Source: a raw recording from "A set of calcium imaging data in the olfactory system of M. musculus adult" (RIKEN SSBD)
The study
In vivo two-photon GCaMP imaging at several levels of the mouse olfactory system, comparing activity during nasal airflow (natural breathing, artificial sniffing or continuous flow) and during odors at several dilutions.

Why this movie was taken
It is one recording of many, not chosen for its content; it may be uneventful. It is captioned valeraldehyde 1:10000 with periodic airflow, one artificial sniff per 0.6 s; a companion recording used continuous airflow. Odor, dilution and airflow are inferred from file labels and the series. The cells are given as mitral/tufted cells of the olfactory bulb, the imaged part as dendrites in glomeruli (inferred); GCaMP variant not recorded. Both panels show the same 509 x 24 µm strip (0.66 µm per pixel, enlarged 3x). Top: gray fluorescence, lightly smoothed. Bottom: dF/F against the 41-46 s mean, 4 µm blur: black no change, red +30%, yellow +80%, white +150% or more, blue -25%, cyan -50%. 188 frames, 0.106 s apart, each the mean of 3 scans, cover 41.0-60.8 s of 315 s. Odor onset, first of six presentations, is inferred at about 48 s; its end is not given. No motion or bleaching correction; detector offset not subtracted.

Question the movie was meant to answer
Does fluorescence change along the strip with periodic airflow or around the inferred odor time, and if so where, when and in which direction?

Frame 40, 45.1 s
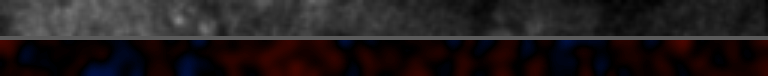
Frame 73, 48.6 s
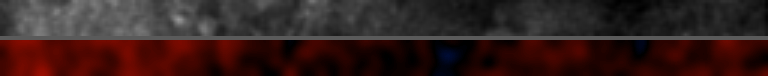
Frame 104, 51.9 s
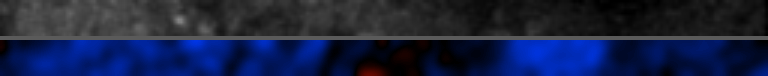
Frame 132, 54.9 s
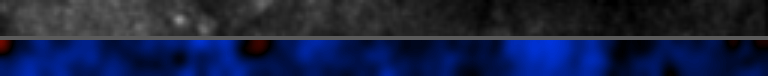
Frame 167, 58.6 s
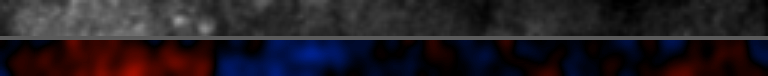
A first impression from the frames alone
The enlarged sniff responses recruit a different map from the main odor response. Seen: at 49.5, 50.0 and 50.5 s the farther round body and its surroundings are only modestly raised or near baseline, while tissue on both sides (the middle side only until 50.0 s) is strongly raised. From 52.2 to 55.1 s the same body and border are among the strongly active places, while the middle stretch and most of the fibre zone are near baseline. Inference: the second phase is not a scaled-down copy of the first, so residual valeraldehyde acting through the same inputs does not fully explain it. Possible causes are release of these cells from odor-recruited inhibition, different sensitivity at low concentration, or a lasting gain in airflow drive. The displayed main-response frames are not its peaks, so the body may have responded more at 49.15 s.

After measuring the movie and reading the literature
Late enhanced sniffs reuse the last odor-sniff map
After the main valeraldehyde response, the enlarged sniff-locked signals lie where the third, weaker odor sniff was still strong; the round bodies were not newly recruited, having responded more during the odor, and the middle of the strip simply dropped out.

Untested first: the cause. Odor in the nose, glomerular sensitivity and the other five presentations cannot be examined here, and the one companion movie, under continuous airflow, has no late phase (0 of 1).

The claim was that enlarged sniff responses after the main odor response recruit a different map, notably a round body and border that had been quiet. I rebuilt fluorescence from the gray panel and measured 11 regions sniff by sniff in the single presentation.

The quiet-body half is wrong. The far body peaks at +1.38, +1.32 and +0.88 in the three odor sniffs, against +0.26 to +0.56 later, and neuropil correction strengthens this. All 11 regions respond more in the first odor sniff than at any late one. The low values came from excerpted frames: 49.5 s is a trough, 50.0 s a falling flank. The reader had warned of this.

The map half holds in part. Seven of 11 regions have enlarged late sniffs; the middle, fibre zone, a spot near 330 µm and the purely airflow-driven area do not (x0.98-1.10). The late increment does not follow the main-peak map (r 0.35, p 0.08). It follows the third odor sniff (r 0.96; 0.92 without the bright glomerulus), in 15 of 16 late sniffs at r 0.86 or more. So the late map is already present before the main response has ended; nothing is added.

My inference is that places still driven as odor wanes persist, presumably because they are more sensitive. The nearest opened paper (PMC12236928) shows early responders kept as concentration falls. My data support that only partly. By bin the first odor frame predicts the late map (r 0.91), but by region it barely does (Spearman 0.20): the far body is late yet persists, and the spot near 330 µm is early yet drops out. The third sniff may also belong to the late phase already, so that match is continuity, not proof of cause. Washout alone does not explain the dip at 50.75 s and regrowth to 53.1 s. A local gain of airflow drive fits the active bins about as well (CV 0.20 against 0.17).

Processing: each frame averages three scans and the color panel is blurred and saturates, but rescaled unblurred gray data give the same map. Shifts are sub-pixel in the tail; about 7% of pixels clip at the peak in the bright glomerulus and far body, understating it. Excerpting produced the wrong half of the claim, not the map difference. The source paper and the likely afterimage paper could not be read. The result is mostly ordinary.

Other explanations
1) Lasting gain of airflow drive limited to some odor-activated places, about 22%. For: ratios x1.82, x1.84, x1.86, x1.95 in four regions with different baselines; absent without sniff pulses. In the 27 bins with a late increase, increment/airflow amplitude varies as little as increment/third-sniff amplitude (CV 0.20 and 0.17), so the two are not separated. Against: far body x1.47 and two patches x1.48, x1.29; 3 odor-driven regions (middle, fibre zone, spot) show x1.00-1.10; the airflow map predicts the increment poorly without the bright glomerulus (r 0.28, p about 0.2). A uniform gain is excluded (airflow-driven area x0.98).
2) Release of the bodies from odor-recruited inhibition as sole cause, about 8%. Against: both bodies (2 of 2) respond more during the odor. As contributor to the dip and regrowth it is untested.
3) Calcium or indicator decay, about 3%. Against: signal is near baseline at 50.75 s, then regrows as full sniff cycles.
4) Motion, focus, display or saturation, about 7%. Shifts sub-pixel; result unchanged without blur. Focus change not directly testable in one plane.

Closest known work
Nearest opened: PMC12236928 (passages read). Earliest-activated glomeruli and M/T cells in mouse bulb are kept across concentrations, later ones depend on concentration. Same: a subset persists while others drop out. Differs: controlled concentrations, no post-odor phase; and here early onset predicts persistence by bin but not by region. Left as new: only the comparison of a post-odor sniff-locked phase with the within-odor maps, in one presentation.
PMC3761593 (Patterson et al. 2013; title seen in reference lists; could not be opened): by title, an odor afterimage. Possibly closer; contents not checked, so priority is unsettled.
PMC3578271 (passages read): OFF responses in juxtaglomerular neurons (3% of responding cells). Differs: here bodies respond more at onset.
PMC6397952 (passages read): M/T cells sensitive to concentration steps. Differs: spikes, no post-odor map.
PMC5719977 and PMC4672005 (passages read): background odor and adaptation; nothing found on this comparison.

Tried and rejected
Recruitment of the round bodies after the odor: rejected, 2 of 2 bodies respond more during it. Uniform airflow gain: rejected (x0.98 in the airflow-driven area). Scaled copy of the main peak: not supported (r 0.35, p 0.08). 'First responders persist' as a general rule: weakened by the region test (Spearman 0.20). Residual odor against local gain: not separable (CV 0.17 and 0.20). Bright glomerulus or blur driving the map match: rejected (0.92 without either). Repeated frames: none. Sniff-locked late phase under continuous flow: not seen, though the odor response is.

